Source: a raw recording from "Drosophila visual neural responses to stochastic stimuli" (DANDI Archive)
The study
The authors altered ion channel expression in single cell types of the fly's motion-detection circuit and asked how the timing of the inputs sets the speed tuning of motion detection. Tm3 neurons give excitatory input to T4, a direction-selective cell type for light edges.

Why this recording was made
It is one of many from Tm3 axons, in control flies and in flies with RNAi against an ion channel. This female has RNAi against the calcium channel cacophony in Tm3. The optic lobe of the living fly was imaged by two-photon microscopy (930 nm) while visual stimuli were used. The single grey panel shows GCaMP6f, brighter when calcium rises. The clip covers raw frames 4707-5486 of 11577, 4 averaged per frame (about 0.31 s each, 0 to 59.69 s, taking 13 Hz as correct; the series header says 3 Hz). Averaging hides faster changes. What was shown during the clip, the scale and the orientation are not recorded. Stored frames appear already motion-corrected; bleaching was not corrected; contrast is fixed within this movie only. Stripes or uniform flicker are probably stray stimulus light. The clip was not chosen for its content.

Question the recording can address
Does the calcium signal in these Tm3 axons change over the minute, and if so where and when?

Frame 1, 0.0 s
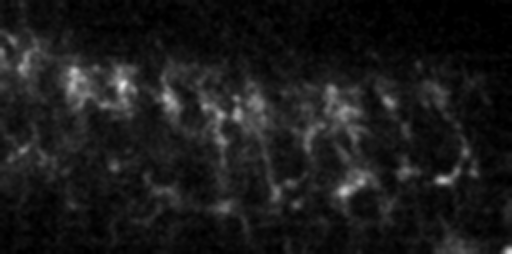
Tm3 neurons carry ON information, the signal of light getting brighter, through the repeated columns of the fly's medulla. In other work, L1 inhibits them through glutamate and brightening relieves that inhibition, with GABA inputs also helping to make the ON response (PMC6845231). Tm3 therefore depolarises at brightening, and its cholinergic axon terminals in the deep medulla excite T4 dendrites. T4 compares inputs with different timing to extract direction. Depolarisation normally opens voltage-gated calcium channels. Cacophony, the fly's Cav2 channel, supplies calcium for transmitter release and may also shape the voltage response. RNAi should reduce it here, though by how much is unknown, so calcium entering through other channels or left-over cacophony could still move GCaMP6f.

At the start, the Tm3 processes form a row of repeating units, as expected of one columnar cell type. Clumped arbors lie along one level, and thin neurites link several of them to swellings at a second level, including a hooked process that ends in a bright tip. The two levels probably are arbors in different layers, but the unrecorded orientation leaves their identity open. Brightness differs between swellings and thin neurites, yet one frame cannot separate higher calcium from more sensor, thicker processes or better focus. This frame is therefore the reference; only changes within the same process can report activity.

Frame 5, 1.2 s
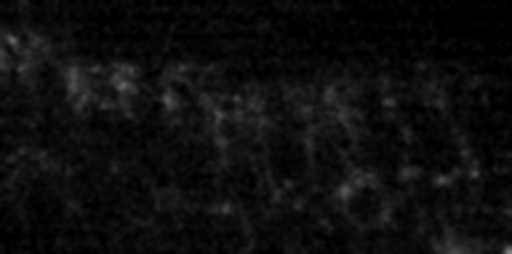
Calcium is falling in the Tm3 axons along almost the whole row. Clumped arbors, linking neurites and deeper swellings all dim step by step from 0 to 1.2 s, with the hooked process and its tip losing much of their signal. The first frame therefore caught raised calcium and is not a resting baseline, as the earlier reference might imply.

Probably excitatory drive has dropped, the axons have repolarised, and pumps and exchangers are clearing calcium, with GCaMP6f's own decay slowing what we see. The shared timing across columns suggests a common cause, perhaps a wide stimulus that ended just before the clip, but the stimulus is unknown. Two neighbouring arbors near one end of the row keep more signal, so the fall is uneven. The outlines stay in place and the tissue background, which carries any stray light, is nearly flat from the first frame, so lost light explains little of the fall. The bright spot at the field's edge dims by about a third, so it is not a steady control and a small focus shift remains possible.

Measurable calcium changes thus survive the cacophony RNAi, through residual Cav2 or other routes.

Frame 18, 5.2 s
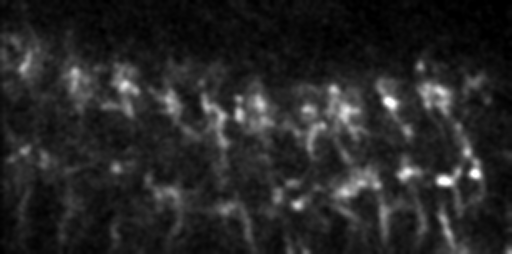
Calcium surges through the Tm3 axons along the whole row after several quiet seconds. From 1.2 to 4.0 s the signal stays low with small fluctuations. By 4.6 s it is no higher than at 1.8 s, so most of the rise occurs within the next 0.6 s. Arbors at both levels, the neurites between them and processes beyond the deeper level light up together, and no travelling order can be resolved.

A shared depolarisation probably opens voltage-gated calcium channels in many columns, perhaps after a wide brightening relieves L1's inhibition. The tissue background lifts slightly at 5.2 s, as stimulus light leaking in would do, but by only a few per cent of what the axons gain, so added light cannot account for the surge. The outlines keep their places and the spot at the field's edge brightens by less than half while the hook's tip brightens about fourfold, which argues against a large focus shift.

The increase is strongest around the hooked process, whereas the two arbors that stayed brighter earlier change less. Sensor amount alone cannot explain that reversal; columns probably differ in baseline or drive. Cacophony RNAi clearly leaves a route for large calcium signals, but without a control, its effect on size or timing is unknown.

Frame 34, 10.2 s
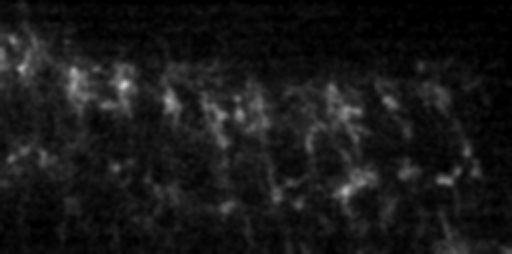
The Tm3 axons hold calcium high for more than four seconds, then lose most of it between 9.5 and 10.2 s. The plateau is not smooth: the whole row dims by about a quarter at 8.3 and 8.9 s and recovers by 9.2 to 9.5 s. GCaMP6f should fade within about a second or so of a brief pulse, so calcium entry must have been renewed throughout. During these seconds the tissue background, which carries stray light, jumps up and down from frame to frame, whereas it was nearly flat in the quiet phase. Probably a flickering stimulus kept depolarising the axons, since Tm3 answers a steady flash only transiently in other work (PMC6845231). By 9.5 s that fluctuation has largely settled, and the axons then empty, by far more than any lost light could explain.

The fall is deepest around the hooked process and the thin neurites beyond the deeper level, while arbors toward the opposite end keep more signal. This uneven loss points to different responses among columns, though a focus shift could contribute. The swelling beside the hook fades to about half by 7.1 s while the hook's tip stays bright, and partly recovers later, so neighbouring terminals may control calcium partly independently.

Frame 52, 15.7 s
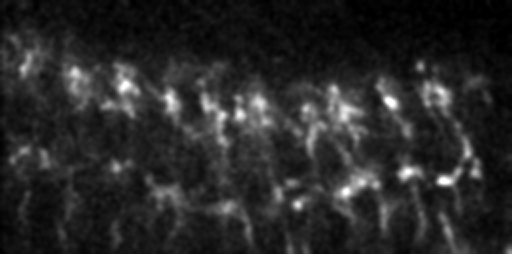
The Tm3 axons lose most of their remaining calcium by about 11.1 s, stay low until about 14.5 s, then refill in a second surge that is still growing between 14.8 and 15.7 s. Arbors at both levels and the thin neurites beyond the deeper one recover the same outlines, so bleaching did not cause the dim phase, although slightly crisper neurites leave room for a small focus change.

The upswing is uneven. At 14.8 s the hook, its tip and neighbouring terminals are already well lit, while arbors toward the opposite end have risen only modestly. By 15.7 s the hook's tip is close to its earlier plateau, but the two arbors at the far end are still well short of theirs and climbing. Drive may reach the columns in sequence, or some columns may simply respond more gradually.

The two rises begin roughly 10 s apart, as do the initial fall and the one near 10 s. The stray light in the background, flat through the quiet phase, starts to fluctuate again as the axons fill. This hints at bouts of flickering light separated by still periods, though two cycles cannot establish a rhythm. The axons' repeated large calcium entry does show that, despite cacophony RNAi, the remaining route is reusable.

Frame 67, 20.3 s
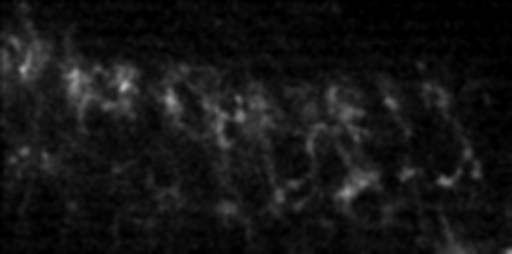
The Tm3 axons hold this second calcium surge for about four seconds, then lose most of it within roughly 0.6 s. The signal fluctuates around its crest from about 16.5 to 19.1 s and sags only slightly by 19.7 s, so on average calcium entry nearly balanced clearance. The stray light in the tissue background again flickers through these seconds, so repeated brief depolarisations probably sustained the plateau. By 20.3 s the hook, its tip, neighbouring deeper terminals and the thin neurites beyond them have dimmed sharply. Entry has probably stopped, leaving pumps and exchangers to empty the axons.

This fall comes about 10 s after the last, strengthening the case for regularly repeated bouts of drive. The background settles back to its quiet level as the axons fall, as the end of a flicker bout would produce; the lost light is far too small to explain the drop. Arbors toward the opposite end again retain more signal, so the column difference is repeatable.

The swelling beside the hook starts this surge dim, brightens only at about 17.2 s and then stays bright about as long as the hook's tip, so its early fade in the first surge is not a fixed pattern.

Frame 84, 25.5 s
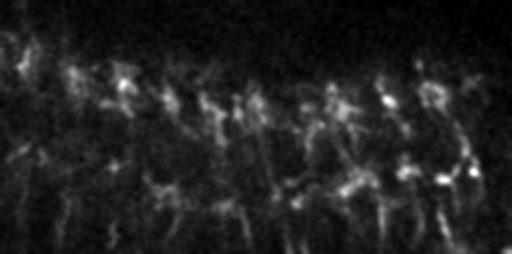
The Tm3 axons finish clearing calcium, stay low for about two to three seconds, then surge a third time. The last of the fall is over by about 22 s, and 23.7 s is among the dimmest moments; most of the refilling comes between 24.6 and 25.5 s. This onset again follows the previous one by roughly 10 s, making repeating drive more convincing. The tissue background, flat during the quiet phase, begins to lift and flicker at 24.6 to 24.9 s, so a new bout of flickering light probably drives the surge, though the stimulus remains unrecorded.

At 24.6 s the hook's tip and several thin neurites beyond the deeper level already show a small rise while most arbors remain dim. Thin processes have much membrane for their volume, so the same calcium influx could raise their concentration sooner; a slight focus change could also reveal them. By 25.5 s terminals and arbors around the hook glow strongest, whereas those toward the opposite end gain less, repeating the uneven upswing at 14.8 s. The edge spot brightens by about 60 per cent over the same second, so focus or light may add a little, but the axons gain several times more. Repeated surges show no obvious exhaustion of the calcium route remaining under cacophony RNAi.

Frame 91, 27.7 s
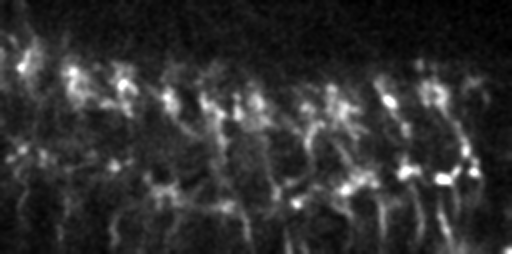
The Tm3 axons keep calcium high after the third surge and still add to it, so entry is probably outpacing clearance. The signal eases across the row at 26.2 s, recovers by 26.5 s and climbs further from 27.1 to 27.7 s. At that same moment the stray light in the background drops below its quiet-phase level, and it lifts again by 26.5 s. The dip is therefore more likely a brief loss of drive during a dark part of the flicker than a chance focus shift, although the averaged frames are too slow to follow single light changes.

The later gain includes arbors toward the end opposite the hook, especially the second column from that end, while the hook and neighbouring deeper terminals also strengthen. The lagging columns thus keep climbing late, as in the second surge, which fits slower or weaker drive, or a shallower calcium response, in those columns.

The ring-shaped arbor above the hook fills in, and some thin neurites change visible course, so focus probably contributes locally. The edge spot brightens further too, so it remains a weak control for imaging changes.

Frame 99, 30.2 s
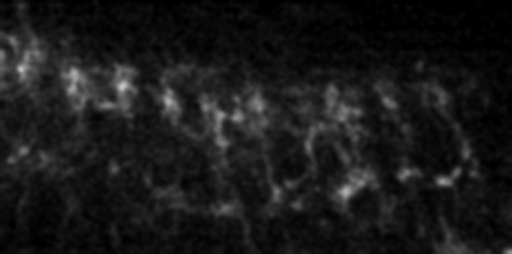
The Tm3 axons keep calcium high until about 29.2 s, begin losing it by 29.8 s and drop steeply by 30.2 s. Depolarising drive has probably ended, so calcium entry no longer offsets clearance. This third large fall follows the second by another 10 s, and the high phase again lasted roughly 5 s. With stray light fluctuating through each high phase and flat between them, 5 s bouts of flicker alternating with 5 s of still light or darkness are a good guess.

The tissue background is banded at 29.8 s, as when light changes during the scan, but on average it is still close to its level in the bout; it reaches the quiet level at 30.2 s, together with the steep axon loss. Timing therefore cannot separate the two, but size can: the background loses only a few per cent of what the axons lose. Lost stray light cannot explain the drop, and calcium clearance with GCaMP6f decay fits better.

The hook, its tip, nearby arbors and the thin neurites beyond the deeper level again empty most, whereas arbors toward the opposite end retain more. The same column difference thus returns with each fall, though differences in sensor level or baseline could contribute.

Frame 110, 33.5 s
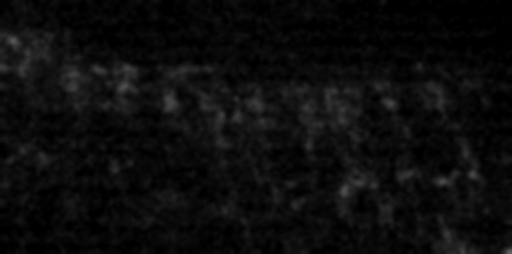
The Tm3 axons finish clearing calcium over about two seconds, dimming steadily from 30.2 to 32.3 s and then staying low to 33.5 s; the slight lift at 32.9 s is within the flicker. The surrounding tissue was already dark, so lost stray light explains little of this tail. Entry has probably nearly stopped, and pumps and exchangers are working off a load built up over seconds, with buffers slowing the decline beyond GCaMP6f's own decay.

Arbors toward the end opposite the hook now lose the most, falling close to the level of the other columns. Much of the extra signal they kept after the drop was therefore delayed emptying, and less of it a fixed difference in baseline or sensor than I allowed. These columns also filled late, so they probably follow the drive more slowly, through later input or slower calcium handling.

No new surge has begun by 33.5 s, still compatible with the roughly 10 s cycle.

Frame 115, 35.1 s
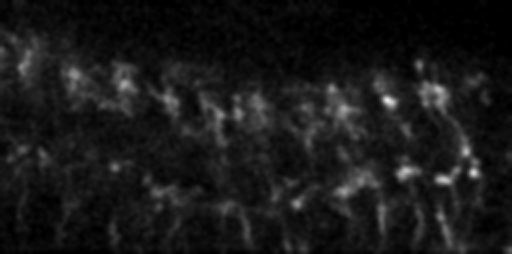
The Tm3 axons stay low in calcium until about 34.5 s, then begin a fourth surge, with most of the rise so far between 34.8 and 35.1 s. The onset again follows the last by about 10 s, so the repeating drive, probably bouts of flickering light, now holds over several cycles. Depolarisation has probably reopened the calcium route left under cacophony RNAi.

At 34.8 s the thin neurites beyond the deeper level already rise, and the deeper terminals near the hook slightly, while the upper arbors barely change, repeating the order at 24.6 s. Denser channels or a high membrane-to-volume ratio could give them this lead, though a focus shift may help reveal the neurites. At this very step the stray light in the background drops below its quiet level, so this bout seems to open with darkness or with dark and light moments blurred together. The quiet phase is therefore probably not full darkness, and extra light cannot have produced the early rise.

By 35.1 s the hook and its neighbours glow strongest, but arbors toward the opposite end start rising in the same 0.3 s step. Their earlier lag therefore looks more like a shallower or slower climb than later input.

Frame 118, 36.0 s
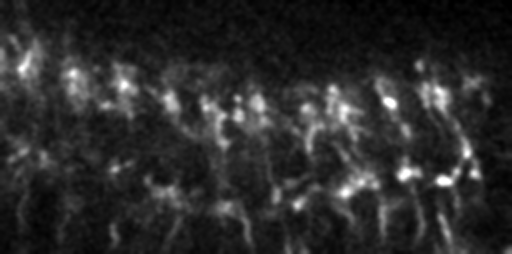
The Tm3 axons keep loading calcium through this fourth surge, so entry still exceeds clearance under what is probably a train of depolarisations. Most gain comes by 35.4 s and again by 36.0 s; a small dip at 35.7 s falls together with a dip in the stray light.

Deeper terminals near the hook and the arbors above them become much brighter, and mid-row arbors also fill. Arbors toward the opposite end about double between 35.1 and 36.0 s, and their deeper terminals, though dim, rise almost as much in proportion. These columns reach most of their usual high level nearly as soon as the hook does, so their late filling is not the same in every surge. Drive that differs between columns and between bouts could explain that better than a fixed slow calcium response.

The background lifts strongly at 35.4 s, even outside the arbors, after the axons had begun to brighten. Stray light therefore cannot explain the onset, though it adds slightly to the later gain. A flicker bout that opened with a dark moment would give this order. The ring-shaped arbor splits into two lobes and linking neurites sharpen, so focus probably contributes locally.

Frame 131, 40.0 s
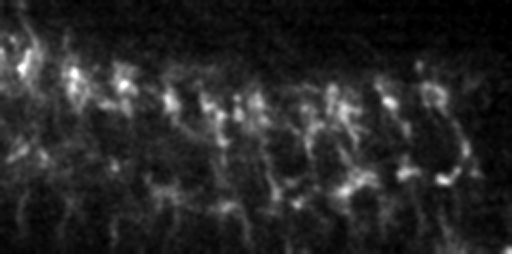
The Tm3 axons hold calcium high until 39.7 s, then begin to lose it by 40.0 s as the fourth surge ends. Calcium entry probably balanced clearance on average for four to five seconds until the drive stopped. The whole row dims at about 36.9 s and recovers by 38.2 s. The stray light falls to a minimum at the same 36.9 s, so a dark moment in the flicker probably let entry lapse, as at 26.2 s.

This fall again follows the last by about 10 s. The tissue background is striped at 40.0 s, as when light changes during the scan, but it is not yet at its quiet level, so it cannot be said to darken before the axons fall. The hook's column, nearby deeper terminals and the thin neurites beyond them fade first. Arbors toward the opposite end barely change, supporting slower emptying there.

During the plateau the swelling beside the hook dims and partly recovers more than once, ending lower while the hook's tip stays bright. Partly separate calcium control thus regains some support, but the ring-shaped arbor also changes, so focus may contribute.

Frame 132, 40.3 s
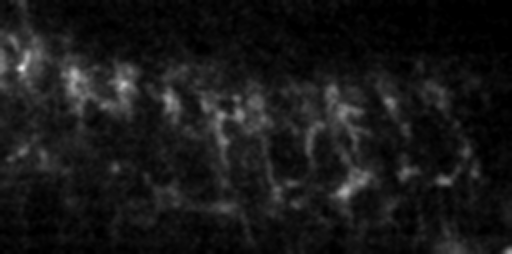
The Tm3 axons now lose calcium steeply all along the row, the fast phase of the fourth fall. Within one 0.3 s step the hook, its tip, the ring-shaped arbor and the neighbouring upper arbor lose about half their signal or more, and the thin neurites beyond the deeper level almost vanish. A drop this quick is close to GCaMP6f's own decay speed, so calcium entry has probably nearly stopped and early clearance is fast; the slow tail seen after the third fall would come later.

The tissue background reaches its quiet level in the same step, but its loss is only a few per cent of what the axons lose, so missing stray light explains little. The preserved outlines argue against a large focus shift.

Arbors toward the opposite end now dim too, but less, matching their slower emptying. Some mid-row linking neurites and the large deeper terminal before the hook's column also keep more signal, so thinness alone does not set how fast a process empties.

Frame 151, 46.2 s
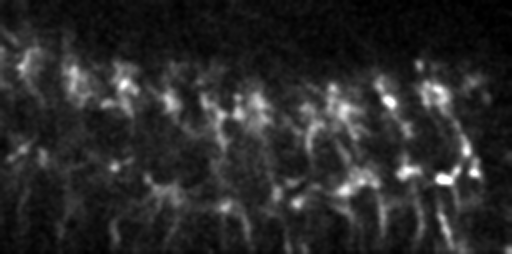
The Tm3 axons finish the fourth clearance, stay low until about 44.3 s, then load calcium in a fifth surge that is well advanced by 45.2 s. Most of the fall is over by 41.2 s; arbors toward the opposite end keep emptying until about 43.1 s while the hook's tip changes less, repeating their slower tail. This onset again comes about 10 s after the last, so regularly repeated bouts of flickering light remain the best explanation.

The climb pauses between 45.2 and 45.8 s, while the stray light stays at or below its quiet level, and resumes at 46.2 s as the light returns. A dark stretch in the flicker probably interrupted entry. From 45.2 to 46.2 s the hook, its tip and neighbouring terminals gain about two thirds, and the two arbors at the opposite end gain nearly 40 per cent from a lower start. Those columns are still short of the hook's progress but are climbing, so a slower or weaker response still describes them.

Thin neurites beyond the deeper level reappear along the row and mid-row linking neurites refill as well. A small focus shift between quiet and active phases could still exaggerate the reappearance of the thinnest ones.

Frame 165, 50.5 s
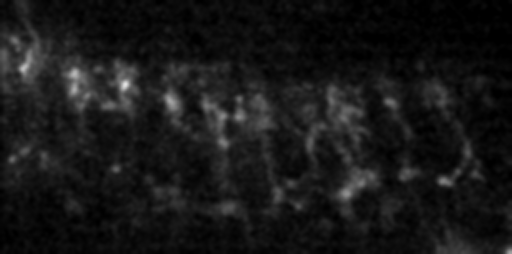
The Tm3 axons hold calcium high through the fifth surge until 49.8 s, then lose much of it by 50.5 s, about 10 s after the previous fall. Entry probably balanced clearance on average until the depolarising drive stopped. The hook's column and neighbouring deeper terminals empty most, whereas arbors toward the opposite end stay comparatively bright.

Those opposite arbors keep gaining through about 48.9 s while the ring-shaped arbor and hook level off or fade slightly. Slow loading and slow emptying therefore describe them in this surge, perhaps through stronger calcium buffering or weaker drive. A process appearing above the endmost arbor leaves focus as a partial cause there.

Nearly the whole row dips at 49.2 s, when the stray light also falls below its quiet level, and recovers by 49.5 s, again as if a dark moment in the flicker briefly cut entry. The swelling beside the hook is low at 48.9 to 49.2 s but bright again at 49.5 s, so this brief dimming is no strong sign of separate calcium control. By 50.5 s the thin neurites beyond the deeper level have almost emptied while the hook and arbors still hold some signal; a focus shift may exaggerate their loss.

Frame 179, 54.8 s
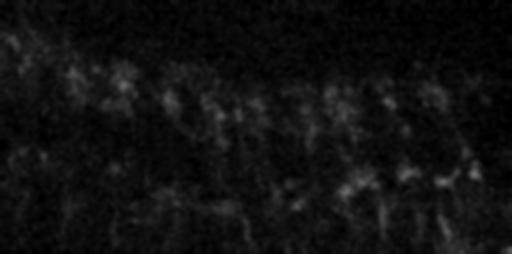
The Tm3 axons finish the fifth clearance and, by 54.8 s, begin a sixth calcium rise, again about 10 s after the previous onset. Most of the remaining fall occurs by 52.0 s and the low is reached near 53.5 s. Arbors toward the end opposite the hook lose the most, repeating their delayed emptying.

The new rise starts in the deeper terminals near the hook and the thin neurites beyond them, while the upper arbors barely change. The neurites showed this lead at 24.6 and 34.8 s as well, so an accidental focus shift is a less likely cause; these compartments may have denser channels or less volume to fill. However, the hook's linking neurite stays faint beside its brighter tip, so a small tissue movement repeated at each onset is still possible. The background begins to lift in the same frame, as expected if a new flicker bout is starting, but by far less than the neurites, so stray light does not explain the rise.

The swelling beside the hook is among the first terminals to brighten, together with the deeper terminals of the neighbouring column.

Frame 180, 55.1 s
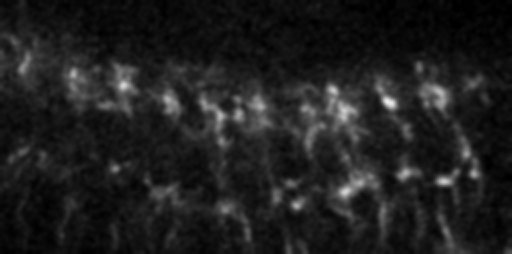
The Tm3 axons enter the steep phase of the sixth calcium surge, with the upper arbors catching up after the deeper terminals led. Within one 0.3 s step these arbors brighten strongly, especially the compact one just before the ring-shaped arbor, which now outshines the deeper terminals. Many calcium channels there have probably opened under a shared depolarisation.

The thin neurites beyond the deeper level near the hook gain much less, having already risen, so the deep-first order holds. Scanning reaches different rows at slightly different times, but one scan takes less than 0.08 s at 13 Hz, and the neurites were about half-way up before the upper arbors moved. Scan delay alone is therefore probably too short to explain the lead.

The hook's linking neurite now lights up, so its earlier faintness was probably a lag in calcium and weaker evidence for movement than I suggested. Sharper processes at the opposite end still suggest some focus change. Arbors there roughly double and their deeper terminals gain in similar proportion, yet both remain well below their usual high level, repeating their shallow start. This sixth large rise shows the calcium route left under cacophony RNAi remains usable.

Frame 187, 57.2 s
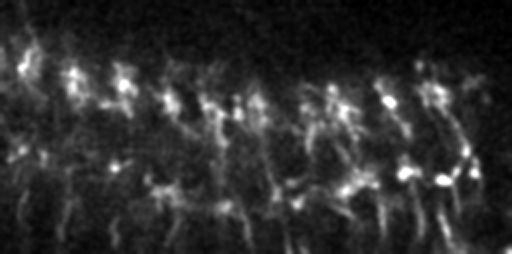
The Tm3 axons keep loading calcium in the sixth surge, but the columns now move at different rates. Mid-row arbors gain only modestly after 56.0 s, so entry there probably comes close to matching clearance. Arbors toward the end opposite the hook climb further from 55.1 to 57.2 s, finishing among the brightest in the upper level. Because they also empty late, slow loading and slow clearance remain a good description, perhaps from stronger calcium buffering or a more gradual drive.

Their deeper terminals also gain by 57.2 s, so their low level at the start of the surge was at least partly a delay. The hook, its tip and the terminal of the neighbouring column strengthen too.

The whole row, the hook's tip included, dims by about a fifth to a quarter at 56.3 s and the tip recovers by 56.6 s, ahead of the upper arbors. The stray light falls at 56.3 s as well, so this is probably another brief lapse of drive within the flicker. The edge spot brightens and the ring-shaped arbor fills in, so focus may inflate some gains.

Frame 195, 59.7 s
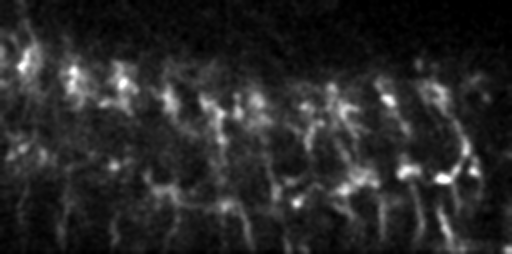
The Tm3 axons keep calcium high to the end of the clip, but the plateau is uneven and lower than its crest. Most columns dim between 57.5 and 58.8 s, rise at 59.1 s and settle slightly lower by 59.7 s, most clearly in the deeper terminals next to the hook. The stray light fluctuates over the same seconds without a lasting drop, so varying drive is a likely cause; channel inactivation or adaptation could add to the sag. The hook's tip changes less, while the ring-shaped arbor and the compact arbor before it weaken more, and a changing arbor shape means focus may contribute.

Arbors toward the opposite end hold much of their late gain, matching slow calcium handling. The swelling beside the hook rises and falls from frame to frame and ends bright, so it shows no lasting fade in this surge.

The next large fall, expected near 60 s, is not captured. Repeated surges about every 10 s, each accompanied by flickering stray light, show robust calcium signalling in these axons despite cacophony RNAi and make bouts of flicker the likely trigger. Without the stimulus record and matched controls, neither that trigger nor the RNAi's effect can be confirmed.

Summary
Tm3 neurons probably receive brightening signals through L1 and excite T4. Depolarisation opens calcium channels, and GCaMP6f reports the balance of calcium entry and clearance. After an initial fall (0-1.2 s), the row of axons loads calcium six times, with onsets near 5, 15, 25, 35, 45 and 55 s. Each complete high phase lasts about 5 s and ends in a fall near 10, 20, 30, 40 and 50 s; the sixth is still high at 59.7 s. Bouts of flickering light fit best: the stray light in the tissue background fluctuates about five times more in high phases than in quiet ones, and brief dips of the whole row (26.2, 36.9, 49.2, 56.3 s) coincide with dark moments. Averaging and GCaMP6f blur the flicker into plateaus. Falls are steep and then slow, as when entry stops and buffered calcium clears. Columns around the hook swing most, while arbors toward the opposite end empty late in every fall and often fill late. The surges do not visibly run down, so a usable calcium route, residual cacophony or other channels, remains despite the RNAi.

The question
Yes: calcium rises and falls repeatedly across both levels of the row, about every 10 s if 13 Hz is correct. The movie answers this clearly for when, and partly for where. Low or falling phases (20.3 s, also 10.2, 30.2 and 40.3 s) contrast with rising or high ones (35.1, 46.2 and 59.7 s), most strongly in the hook's column, nearby deeper terminals and thin neurites beyond them. Returning brightness argues against bleaching. Stray light changes by only a few per cent of the axon signal, so it cannot explain the surges or falls, though it switches off at the same time. Small focus or tissue shifts between phases blur local differences. Two control recordings of this dataset show no comparable regular bouts, so the RNAi's effect cannot be judged by matching responses to the same stimulus.

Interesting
1. Columns differ in size and speed of response. The late emptying is consistent; the late filling varies, being slight in the fourth surge. Drive, calcium buffering or knockdown may vary along the row. I am fairly sure of the pattern, unsure of the cause. Map receptive fields, then flash each column equally while imaging calcium and a reference fluorophore.

2. Thin neurites beyond the deeper level, and to a lesser extent the deeper terminals, lead the upper arbors at 24.6, 34.8 and 54.8 s. Denser channels or less volume could explain this. Confidence is low to moderate: scan delay (under 0.08 s) is probably too short, but tissue movement locked to the stimulus could reveal the neurites. Use fast volumetric imaging with a calcium-insensitive marker.

3. Calcium stays high for seconds, although Tm3 responses to steady flashes are transient (PMC6845231). In another fly with the same RNAi, whose stray light stepped on and stayed steady for about 2 s, the axons peaked and lost more than half of that peak within about 1 s. Renewed entry during flicker therefore explains these plateaus better than channels that fail to inactivate. Compare control and RNAi axons during known steps and flicker, with voltage and calcium imaging.

